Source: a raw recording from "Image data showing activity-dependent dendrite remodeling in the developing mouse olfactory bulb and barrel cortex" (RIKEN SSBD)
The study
The collection holds two-photon calcium imaging of the olfactory bulb in first-week mice, when mitral cells prune their primary dendrites to a single glomerulus. Some recordings have no stimulus; others are amyl acetate trials at P6 in a control pup or OSN-TeNT pups, whose olfactory sensory neurons express tetanus toxin light chain, a blocker of transmitter release.

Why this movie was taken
It is one of several OSN-TeNT odour trials, in vivo at P6, with GCaMP6f in mitral/tufted cells (dendrites; glomerular layer inferred). Left: fluorescence in grey, fixed contrast. Right: dF/F of the same field, black (0 or less) through purple and orange to pale yellow (1.3 or more), against a running 120 s median, so slow changes are reduced. One plane, 509 x 509 µm; 465 frames 1.288 s apart, each the mean of 3 scans, 0 to 599 s. Odour lasted some tens of seconds; timing, number of applications and wakefulness are not recorded, and the stated dilution differs (1/1000 or 1 in 100). No motion or bleaching correction: movement and focus drift change both panels; fine speckle is noise.

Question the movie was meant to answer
What calcium activity, if any, occurs in mitral/tufted cells of an OSN-TeNT pup during an odour trial, and where and when?

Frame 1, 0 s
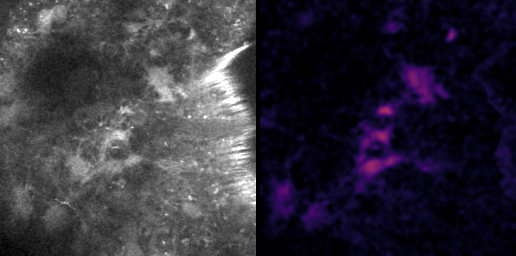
Mitral and tufted cells, the output neurons of the olfactory bulb, extend dendrites into glomeruli, where sensory axons normally excite them with glutamate. Within a glomerulus, dendritic glutamate spillover and gap junctions couple sister cells, while periglomerular and short-axon cells inhibit them. In the first postnatal week these cells are still pruning several primary dendrites down to one, a process thought to be guided by activity. Here tetanus toxin light chain cleaves VAMP2 in the sensory neurons, so odour should excite those neurons without their releasing much transmitter. The trial tests whether mitral/tufted dendrites still show odour-locked calcium, or only activity generated within the bulb.

The network is already partly active. GCaMP6f reports raised calcium in several separate dendritic patches: a mesh of processes around a dark, unlabelled space, a compact tuft nearby, and weaker neighbours, while much of the labelled neuropil stays near baseline. Whole patches light up rather than single threads, which suggests coupled dendrites sharing a glomerulus, though their borders are inferred. With odour timing unknown, one frame cannot separate spontaneous firing from a response. The weak signal along the bright, serrated tissue edge follows structure and is probably movement.

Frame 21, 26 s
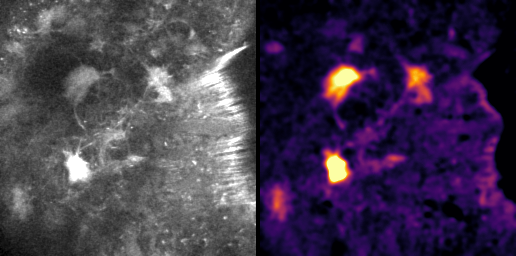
The mitral/tufted network falls silent and then fires a far stronger, more widespread burst. The patches active at the start are back at baseline by 4 s and stay quiet until about 17 s. At 22 s one dendritic patch rises while others barely stir; by 26 s that patch has faded and several separate tufts are active together, two of them at the top of the dF/F scale.

Membership shifts between events. The tuft near the tissue edge and a weaker patch were already active at 0 s, and the tuft across the field from the edge joined them weakly at about 1 s; the tuft beside the ring of processes, now one of the two strongest, barely took part then. Calcium also fills thin processes leaving the tufts, consistent with spikes spreading through primary dendrites. So each tuft could belong to one or a few cells, not necessarily a whole glomerulus. The surrounding neuropil rises weakly too, perhaps from many dendrites, including out-of-focus ones.

Quiet followed by shared activity suggests recurrent excitation within the bulb, probably by dendritic glutamate, but an odour trigger remains possible. The flare along the tissue edge at 4 s is movement.

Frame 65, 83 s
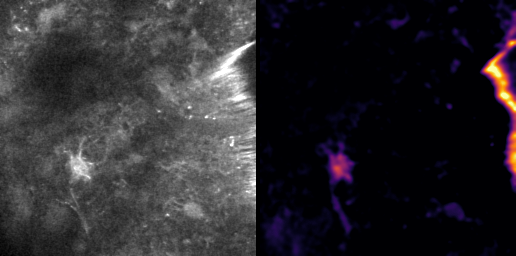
The mitral/tufted network carries its burst on for about 5 s, shows a brief event in a different set of dendrites, and fires a second shared burst from 50 s. As the tuft beside the ring fades, the other three tufts saturate and calcium moves into the ring and a rounded patch. At 31 s two clusters of processes at the field's margin, almost silent until then, flash to the top of the scale and fade within about 5 s. The tuft across the field collapses in that same frame, the others one frame later. Movement would not brighten such fine structures so selectively; this could be a separate input, perhaps odour, that also recruits inhibition.

At 36 s the tuft beside the ring fires alone. It rises first again at 50 s, and this time the other tufts follow, peaking at 54 to 57 s. The ring and patches outlast them to about 63 s, longer than GCaMP6f decay alone, so late members probably kept firing. One small patch beyond the ring is still active alone at 67 s.

After quiet at 74 s, the tuft beside the ring raises calcium once more at 83 s, with a thin process running from it. It can evidently fire with or without recruiting the network. Glutamate released between mitral/tufted dendrites generates spontaneous activity at this age in normal pups (PMC11873734), which could explain such bursts.

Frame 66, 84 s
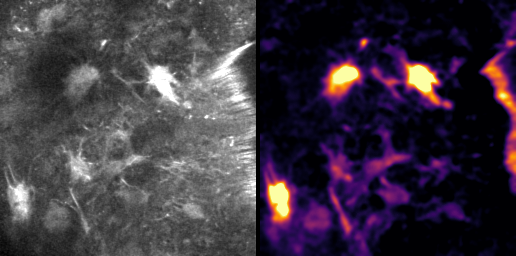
Mitral/tufted dendrites across the field fire together within one frame, about 1.3 s. GCaMP6f takes three tufts that were near baseline at 83 s to the top of the dF/F scale, while branching processes and patches between them rise more weakly. The tissue edge barely moves, so refocusing is unlikely to explain this.

The tuft already active at 83 s does not grow with the others: its calcium stays about the same, while its thin process brightens. Its activity ran straight into a shared burst, as at 50 s, although at 36 s it fired without one. It may therefore help ignite the burst, or simply reach threshold first under the same drive.

The strongest tufts lie roughly 145 to 365 µm apart, probably in different glomeruli. Gap junctions between sister cells would not readily link them; longer-range excitation within the bulb or shared input could. Odour-driven residual release remains possible.

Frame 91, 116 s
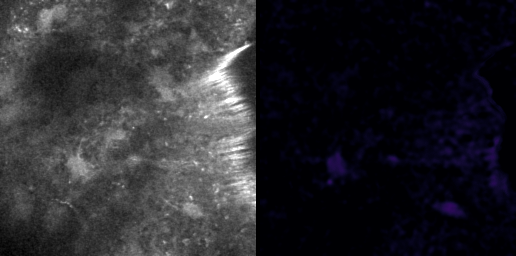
The shared burst passes from one set of mitral/tufted dendrites to another, then stops. By 89 s one leading tuft has lost most of its calcium and another is fading, while a third stays high. Branching processes around the unlabelled space and several patches, some barely active at 84 s, strengthen instead. GCaMP6f alone would decay everywhere, so these late members must have been fired later, probably by excitation relayed within the bulb.

By 94 s nearly all dendrites are at baseline, apart from one late patch and a weaker one. Inhibition, transmitter depletion or spike afterhyperpolarisation could end the burst. The tissue edge also returns to its earlier position, so movement may exaggerate the loss of fine processes, but the uneven fading of the tufts at 89 s precedes that shift.

During the following quiet, one small patch raises calcium alone at 106 s, is back down by 111 s, and stirs again with one tuft at 116 s. These weak events suggest local firing that fails to recruit the network.

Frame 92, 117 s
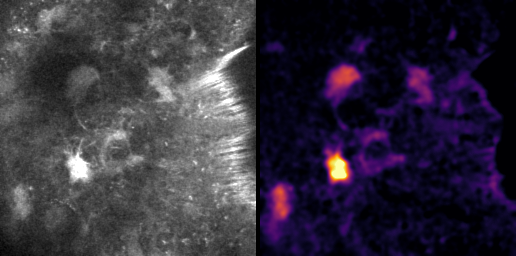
The mitral/tufted network ignites again: within one frame, GCaMP6f takes the tuft that was stirring at 116 s to the top of the dF/F scale, while separate tufts to either side and one nearer the tissue edge rise from baseline to intermediate levels. Processes ringing the unlabelled space rise more weakly. My reading of the 116 s stirring as failed local firing needs revising for this tuft, whose weak rise was probably the start of the burst.

One responding tuft has calcium continuing into a thin, curved stalk, as expected if spikes invade a primary dendrite. The small patch that stirred at 116 s drops out instead; fine structures also changed, so a focus shift may contribute, though it would not readily explain such strong rises in separate tufts.

Shared bursts have now begun roughly 30 s apart four times. That rhythm fits recurrent excitation followed by slow recovery within the bulb better than one odour application, but repeated odour pulses remain possible.

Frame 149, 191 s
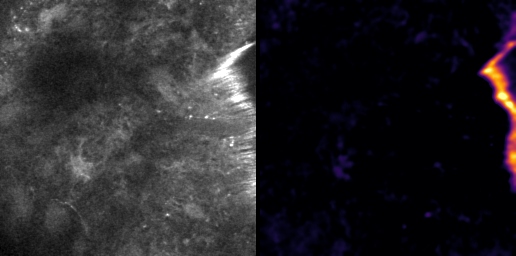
The mitral/tufted network completes the 117 s burst, shows a second brief event in the margin clusters, and fires another shared burst. As the leading tuft fades, its three partners saturate by 119 s and the ring and rounded patch stay active for about 10 s; by 142 s dendrites are at baseline. At 165 s the tuft beside the ring is again among the first to rise, then weakens as the other three reach the top of the scale. Its weak signal at 167 s therefore reflects an early end, not weak recruitment. This burst began 48 s after the last, so the 30 s rhythm is not strict.

At 151 s the two margin clusters seen at 31 s flash again to near the top of the scale, with a thin curved process over the ring and a fine process beyond it, and fade within 4 s. The burst tufts stay silent. A 120 s repeat in the same dendrites, outside any burst, suggests a repeated input such as odour or its airflow.

An oval patch with a tapering process rises at 155 s and more dimly later. At 178 and 191 s the tissue edge shows sustained displacement, which may hide some dendrites, though the tuft beside the ring remains visible and almost silent.

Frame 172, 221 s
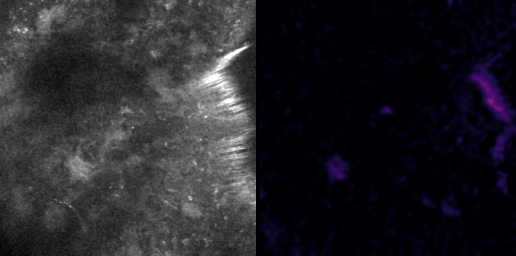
The mitral/tufted network ignites another shared burst, hands it between neighbours and is quiet again within about 10 s. At 192 s four tufts rise together within one frame: those across the field, near the tissue edge and at the far margin to about the top of the scale, and the one beside the ring strongly. The last is back to baseline one frame later, again the shortest-lived member. By 196 s GCaMP6f is strongest in the far-margin tuft, with moderate calcium in the rounded patch beside it, the edge tuft and the ring. By 201 s the far-margin tuft has almost returned to baseline, while its neighbour is brighter and the ring and linking processes remain active. This repeats the handover of the 84 s burst, so later members are probably driven by relayed excitation. Tissue shift may affect faint structures, but not readily this exchange.

All dendrites are near baseline from 207 to 216 s. Coming 27 s after the burst that began at 165 s, this event again fits slow recovery. At 221 s the tuft beside the ring rises weakly with two small patches; a new burst could be starting, but slight displacement may contribute.

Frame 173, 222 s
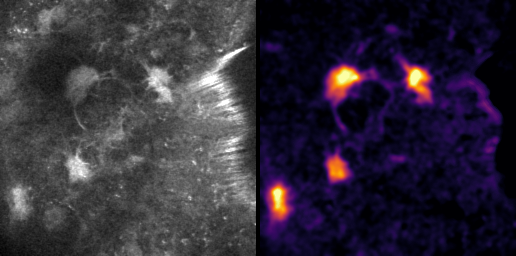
The mitral/tufted network ignites again, so the weak rise at 221 s was probably the start of a shared burst. Within one frame GCaMP6f reports strong calcium in the tuft that was stirring, while three tufts that had been near baseline overtake it and reach the top of the scale. As at 84 s, the early tuft is not the strongest member; it may simply reach threshold first, with amplitude set by how many cells or spikes each tuft contributes.

One of the strongest tufts has calcium continuing into thin processes that curve around the unlabelled space, as expected if spikes spread through its dendrites. The space could be an unlabelled glomerulus or a vessel. The two small patches seen at 221 s drop out as the tissue edge shifts, so they were probably displacement, but movement would not readily light several separated tufts.

This onset comes about 30 s after the previous burst ignited at 192 s, supporting recurrent excitation with slow recovery, though odour pulses are not excluded.

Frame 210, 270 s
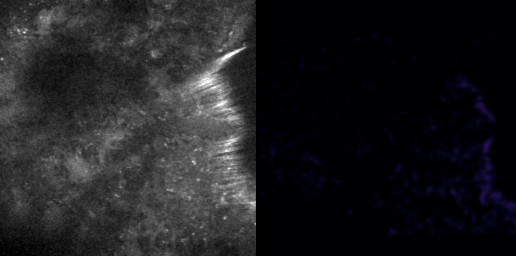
The mitral/tufted network ends its burst with another handover, then enters the longest quiet spell seen so far. By 230 s the four leading tufts have lost most of their calcium: one keeps a moderate signal, the one nearest the tissue edge a weak one. A rounded patch that barely responded at 222 s has meanwhile become one of the strongest members. GCaMP6f decay cannot produce that rise, so this patch probably fired late through relayed excitation.

From 238 to 270 s dendrites stay near baseline, apart from small isolated signals, the largest in the far-margin tuft at 266 s, that recruit nothing. One of the leading tufts remains recognisable throughout but silent, so loss of focus is unlikely to explain the quiet. A burst due near 250 s does not occur. My roughly 30 s rhythm is therefore irregular: recovery may permit a burst, while chance local firing triggers it. Lower excitability or stronger inhibition could prolong the silence; an odour effect cannot be judged.

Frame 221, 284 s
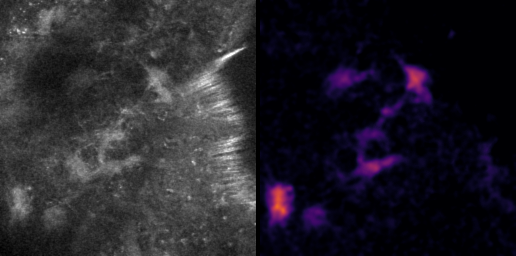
The mitral/tufted network shows a third margin-cluster event and then ends a rest of about 50 s with another shared burst. At 271 s the two clusters at the field's margin flash from near baseline to about the top of the scale, with the thin curved process over the ring, and fade within 4 s while the main tufts stay silent. The same dendrites did this at 31 and 151 s. Intervals of 120 s to within a frame or so do not resemble the irregular bursts, so an external clock is likely: odour application, or its airflow or sound. Fine processes light selectively, so the small tissue shift at each event cannot explain them.

The tuft beside the ring fires briefly at 274 s and stirs again at 281 s, just before the shared burst. By 284 s GCaMP6f has risen in the tuft near the tissue edge, the far-margin tuft, the ring and two weaker members, and a thin calcium-filled process joins the edge tuft to the ring. The burst reaches only about half the dF/F of earlier ones despite the longer rest, so recovery time alone probably does not set its size.

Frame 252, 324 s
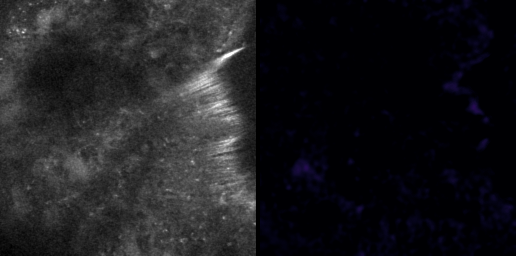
The mitral/tufted network ends its 284 s burst quickly and stays mostly quiet for the next 30 s or so. By 290 s GCaMP6f is back near baseline in the tuft beside the tissue edge, while the far-margin tuft and the lower ring processes keep a weak signal. A short process below the ring and a few small patches are newly but faintly active, so any handover is much weaker than in earlier bursts, and slight tissue movement may contribute.

All these dendrites are near baseline at 297 s. At 305 s one weaker member of the 284 s burst raises calcium again for a single frame, with only a trace in the edge tuft, and nothing follows. This is probably local firing that failed to recruit the network.

At 324 s a patch beside the ring rises faintly; it could be starting a burst, but the edge shifts too. Another gap of about 40 s without a strong burst again suggests irregular ignition and gives no clear sign of an odour response.

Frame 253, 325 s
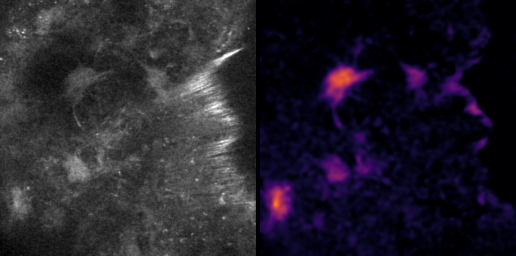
The mitral/tufted network ignites again about 40 s after the 284 s burst. Within one frame, GCaMP6f rises strongly in two widely separated tufts, one across the field from the tissue edge and one at the field's far margin, and moderately in a third between them and in the tuft near the edge. No tuft reaches the top of the dF/F scale, so this may be the rising phase or a smaller burst.

The patch that rose faintly at 324 s falls back while the tuft beside it activates, so it probably did not start this burst. This onset therefore shows no clear leader; the trigger may lie outside this plane or recruit the tufts too fast to resolve.

Calcium also fills a tapering process and a thin curved stalk leaving one strong tuft, consistent with spikes invading its dendrites. The edge signals are partly movement, which would not readily light separate tufts. Irregular timing still favours spontaneous ignition, without excluding odour.

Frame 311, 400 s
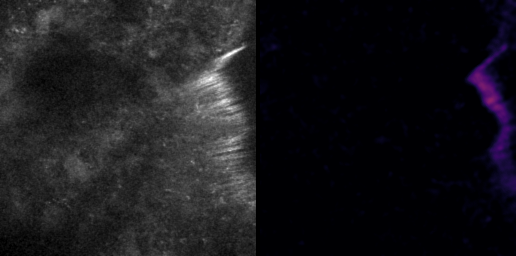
The mitral/tufted network ends its 325 s burst, rests, and fires another full shared burst at 378 s, followed by a fourth margin-cluster event. By 338 s GCaMP6f is near baseline in the leading tufts, and little happens until 376 s apart from a brief rise beside the ring at 341 s.

At 376 and 377 s a small round body, roughly 15 to 20 µm across and perhaps a tufted cell body, raises calcium alone. In the next frame the tufts across the field and at the far margin ignite, and the edge tuft becomes the strongest by 380 s. One coincidence cannot show that this cell triggered the burst. The rounded patch and ring peak at 383 to 384 s and the ring remains active at 387 s, so the signal then is the burst's late phase.

At 391 s the two margin clusters flash again, 120 s after their third event, with a nearby patch, the thin curved process over the ring and the rounded patch; the burst tufts hardly respond. All fade within about 5 s, and dendrites are quiet by 400 s. Four equal intervals' worth of recurrence in one ensemble, indifferent to when bursts occur, argues strongly for an external stimulus, probably odour delivery.

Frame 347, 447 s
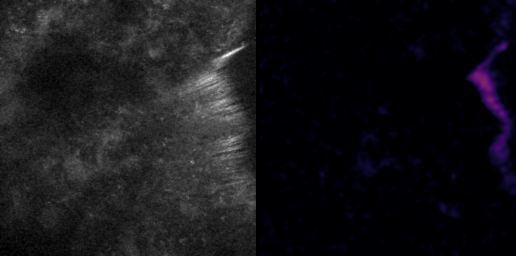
The mitral/tufted network fires another complete shared burst in an otherwise quiet interval. Dendrites are near baseline at 408 s and little changed at 416 s. At 418 s GCaMP6f rises together in the tufts across the field, near the tissue edge and at the far margin, and all three reach about half the dF/F scale by 421 s. The ring processes and the rounded patch join moderately and peak last, so the moderate signal in the ring, edge tuft and a long thin process at 423 s is the burst's tail. By 426 s nearly all are at baseline.

The tuft beside the ring, usually among the first to rise, lags slightly here and stays weak, so this assembly can ignite without a visible lead from it. The tissue edge draws back sharply at 423 s, but the tufts had risen before that, so refocusing does not explain the event. It comes 40 s after the 378 s burst, within the range of earlier gaps.

At 447 s the lower ring processes and a small separate patch stir faintly. The edge is placed much as at 439 s, so weak local firing is likely, possibly a burst's start.

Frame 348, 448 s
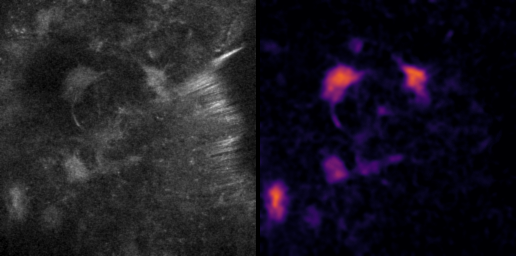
The mitral/tufted network ignites in another strong shared burst, 30 s after the one at 418 s. Within one frame, GCaMP6f rises from baseline to high levels in three widely separated tufts: one near the tissue edge, one across the field, and one at the far margin. A fourth tuft beside the ring rises moderately. The tissue edge shifts, but small neighbouring structures stay in place, so refocusing would not readily explain this.

The lower ring processes that stirred at 447 s strengthen only modestly, so they may have been early, weak members; the separate patch drops out. Calcium again fills the curved stalk below one strong tuft, as at 325 s, consistent with spikes invading the same dendrite.

The same tufts have now fired together at 378, 418 and 448 s, so the assembly remains excitable. Its recurrence favours an internally generated burst, perhaps triggered by chance firing. The burst falls 57 s after the last margin-cluster event, not on its 120 s schedule, so any odour application timed to that schedule is unlikely to have triggered it directly.

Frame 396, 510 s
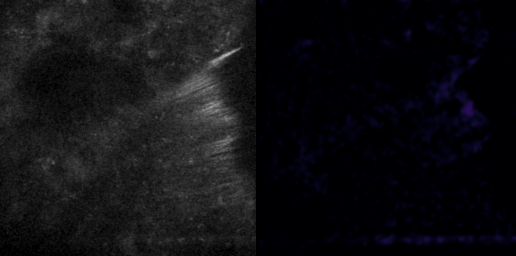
The mitral/tufted network lets its 448 s burst pass to later members and then shows no shared burst for roughly 50 s. The tufts peak at 448 to 449 s; the tuft across the field then fades within a few seconds, while the edge tuft, the far-margin tuft and the rounded patch stay active and the processes below the ring peak near 453 s. By 458 s GCaMP6f is near baseline in the far-margin tuft and the tuft beside the ring, with a weak signal left in the edge tuft and the ring. The uneven order repeats earlier handovers, so late members probably fired longer or later.

From 469 to 500 s dendrites stay near baseline, apart from a faint rise in the far-margin tuft and its neighbour at 497 s that recruits little. The tuft beside the ring remains recognisable but silent, so loss of focus does not readily explain the quiet, although the field has dimmed to about a third of its early brightness and weak events could be lost.

At 510 s the weak signal along the tissue edge is probably movement. Slow recovery, stronger inhibition or simply no local trigger could sustain the silence.

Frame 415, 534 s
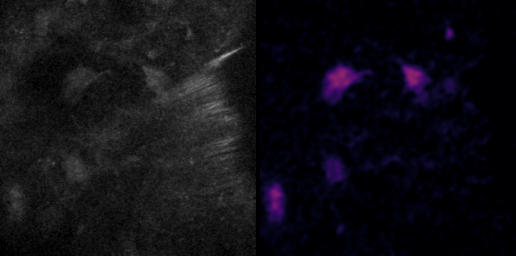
The mitral/tufted network shows a fifth margin-cluster event at 511 s and then breaks its silence with a shared burst about 86 s after the last. At 511 to 512 s the two clusters at the field's margin rise from baseline to more than half the scale, with the nearby patch, the thin curved process over the ring and weakly the rounded patch, and fade by about 515 s. This is again 120 s after the previous event in the same dendrites. Their fine shape is preserved and the burst tufts stay silent, so this is calcium rather than movement, although the diffuse flare toward the tissue edge is partly movement. The timing strongly suggests a stimulus response, probably to odour.

Dendrites stay near baseline from 518 to 527 s, and at 531 s only the tuft beside the ring stirs faintly. By 534 s GCaMP6f has risen in the tufts of the 448 s burst: those near the tissue edge, across the field and at the far margin are strongest, the early tuft weaker. As before, the first to stir is not the strongest. Calcium also fills the tapering process leaving the tuft across the field, consistent with dendritic spikes. The long rest has not yet yielded a larger burst, although the field's dimming makes its size hard to compare.

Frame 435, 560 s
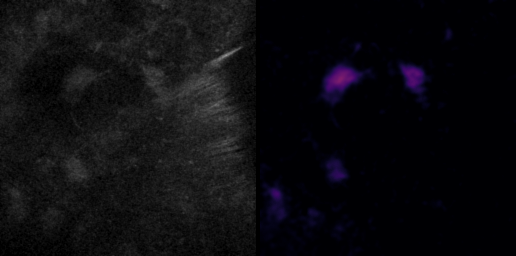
The mitral/tufted network ends its 534 s burst abruptly, rests for about 20 s and then re-recruits the same assembly. Only one frame after its peak GCaMP6f is near baseline in all four tufts, with at most a trace in the ring, so firing probably stopped within a second or two and was hardly relayed onward, unlike earlier handovers. Dendrites show no clear activity at 556 s, yet at 560 s the tufts across the field and near the tissue edge are again strongest, with weaker calcium at the far margin and beside the ring. The edge barely moves, so refocusing is an unlikely cause.

Calcium faintly fills the curved stalk below the strongest tuft, again suggesting dendritic spikes, and a small patch near the far margin joins weakly. The 26 s gap matches the earlier shorter intervals and fits refractory recovery plus chance ignition. The burst falls well off the 120 s schedule of the margin clusters, so it is unlikely to be a direct response to the same stimulus.

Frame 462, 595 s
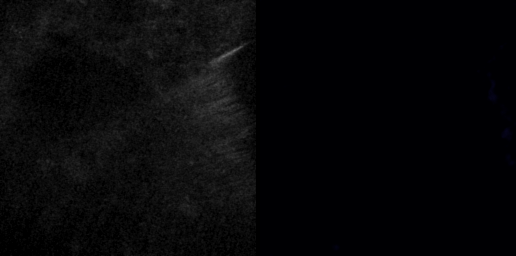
The mitral/tufted network lets its 560 s burst end unevenly and then shows no further burst before the recording closes. The edge tuft peaks about a second after the tuft across the field. By 565 s GCaMP6f is near baseline in the tufts across the field and beside the ring, while a fading signal remains in the edge tuft, at the far margin and in the ring, which joined last. This weak handover differs from the abrupt, uniform stop after 534 s.

From 572 s all dendrites are at or below baseline. The whole field has been dimming since about 140 s, and by now has lost roughly nine-tenths of its early brightness, so focus drift or bleaching could hide even a sizeable burst.

Across the trial two patterns separate. One assembly of tufts fired together repeatedly and irregularly, which favours bursts generated within the bulb, because sensory transmitter release should be blocked. A different set of dendrites at the margin flashed at 31, 151, 271, 391 and 511 s, a regularity that points to a repeated stimulus, probably odour; the next would fall after the recording ends.

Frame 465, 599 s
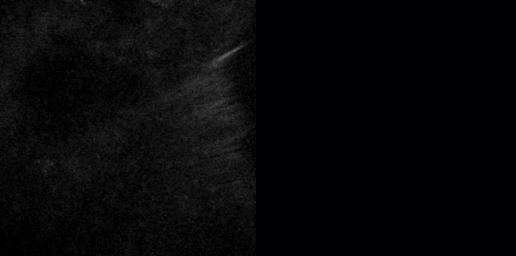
The mitral/tufted network shows no detectable burst in the last four seconds, sampled here without gaps. GCaMP6f stays at or below its running baseline in every dendritic patch, and the faint trace along the tissue edge, probably movement, is gone by 599 s. A small cluster of spots across the field becomes slightly clearer in raw fluorescence without any positive dF/F, so it is not evidence of firing.

This quiet is weak evidence about the network. The whole field remains dim, and a general loss of excitation or collected light would shrink real calcium rises or push them below zero.

The cells may simply be between bursts, since longer silences occurred earlier, but lost signal cannot be excluded. The ending therefore adds nothing for or against an odour effect; the case for bursts generated within the bulb rests on the earlier irregular activity, and the case for a stimulus response on the margin clusters' regular 120 s recurrence.

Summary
Mitral/tufted cells send dendritic tufts into glomeruli, where sensory axons would normally excite them; here tetanus toxin should block that release. The cells were active nonetheless, in two distinct patterns.

First, the same widely separated tufts, and processes ringing an unlabelled space, fired together in brief bursts: at 26, 50 to 57, 84, 117, 165, 192, 222, 284, 325, 378, 418, 448, 534 and 560 s, 24 to 86 s apart. Rises took one or two frames, and most bursts faded within about 10 s, passing from tufts to ring and patches. Calcium filled thin stalks, consistent with dendritic spikes. In normal pups, dendritic glutamate spillover generates such spontaneous activity within the bulb (PMC11873734).

Second, two clusters at the field's margin, with a thin process over the ring, flashed at 31, 151, 271, 391 and 511 s and faded within about 5 s. The field dimmed from about 140 s, so the final silence is uninformative.

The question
The movie answers this largely. Strong calcium activity occurs in mitral/tufted dendrites of this OSN-TeNT pup, too selective for movement. The bursts are irregular and probably spontaneous.

The margin clusters probably do respond to the stimulus. They recur every 120 s, to within a frame or so, and at no other time, in a pattern unlike the bursts. The schedule is not recorded, so odour cannot be separated from airflow, sound or a startle. If odour is the cause, release may be incompletely blocked in some sensory neurons, or another route may exist. Three other OSN-TeNT trials show nothing comparable, but their fields are noisier. A control pup, blank-air trials and valve times are needed.

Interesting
1. Clock-like and irregular activity use different dendrites. The burst tufts stay almost silent at 151, 271, 391 and 511 s, and the 26 s burst collapses as the 31 s event begins, perhaps through inhibition. The separation is quite certain; the inhibition is a guess. Blank air and local receptor block would test both.

2. Bursts have a preferred order. The tuft beside the ring is first or among the first in nearly all, stirs alone before several (50, 83, 116, 221, 281, 531 s) and fades first, while ring and rounded patch come late. It also fires alone without a burst (36 s), so it may be a trigger that often fails, or simply the most excitable member. I am moderately sure; faster imaging and stimulation of that tuft would tell.

3. Clear bursts weaken after 222 s, from the top of the dF/F scale to about half and then a third, while the margin clusters stay strong to 391 s. Excitability may fall, but dimming and a drift of several micrometres also could explain it. My confidence is low; motion-corrected recordings with a structural marker would help.

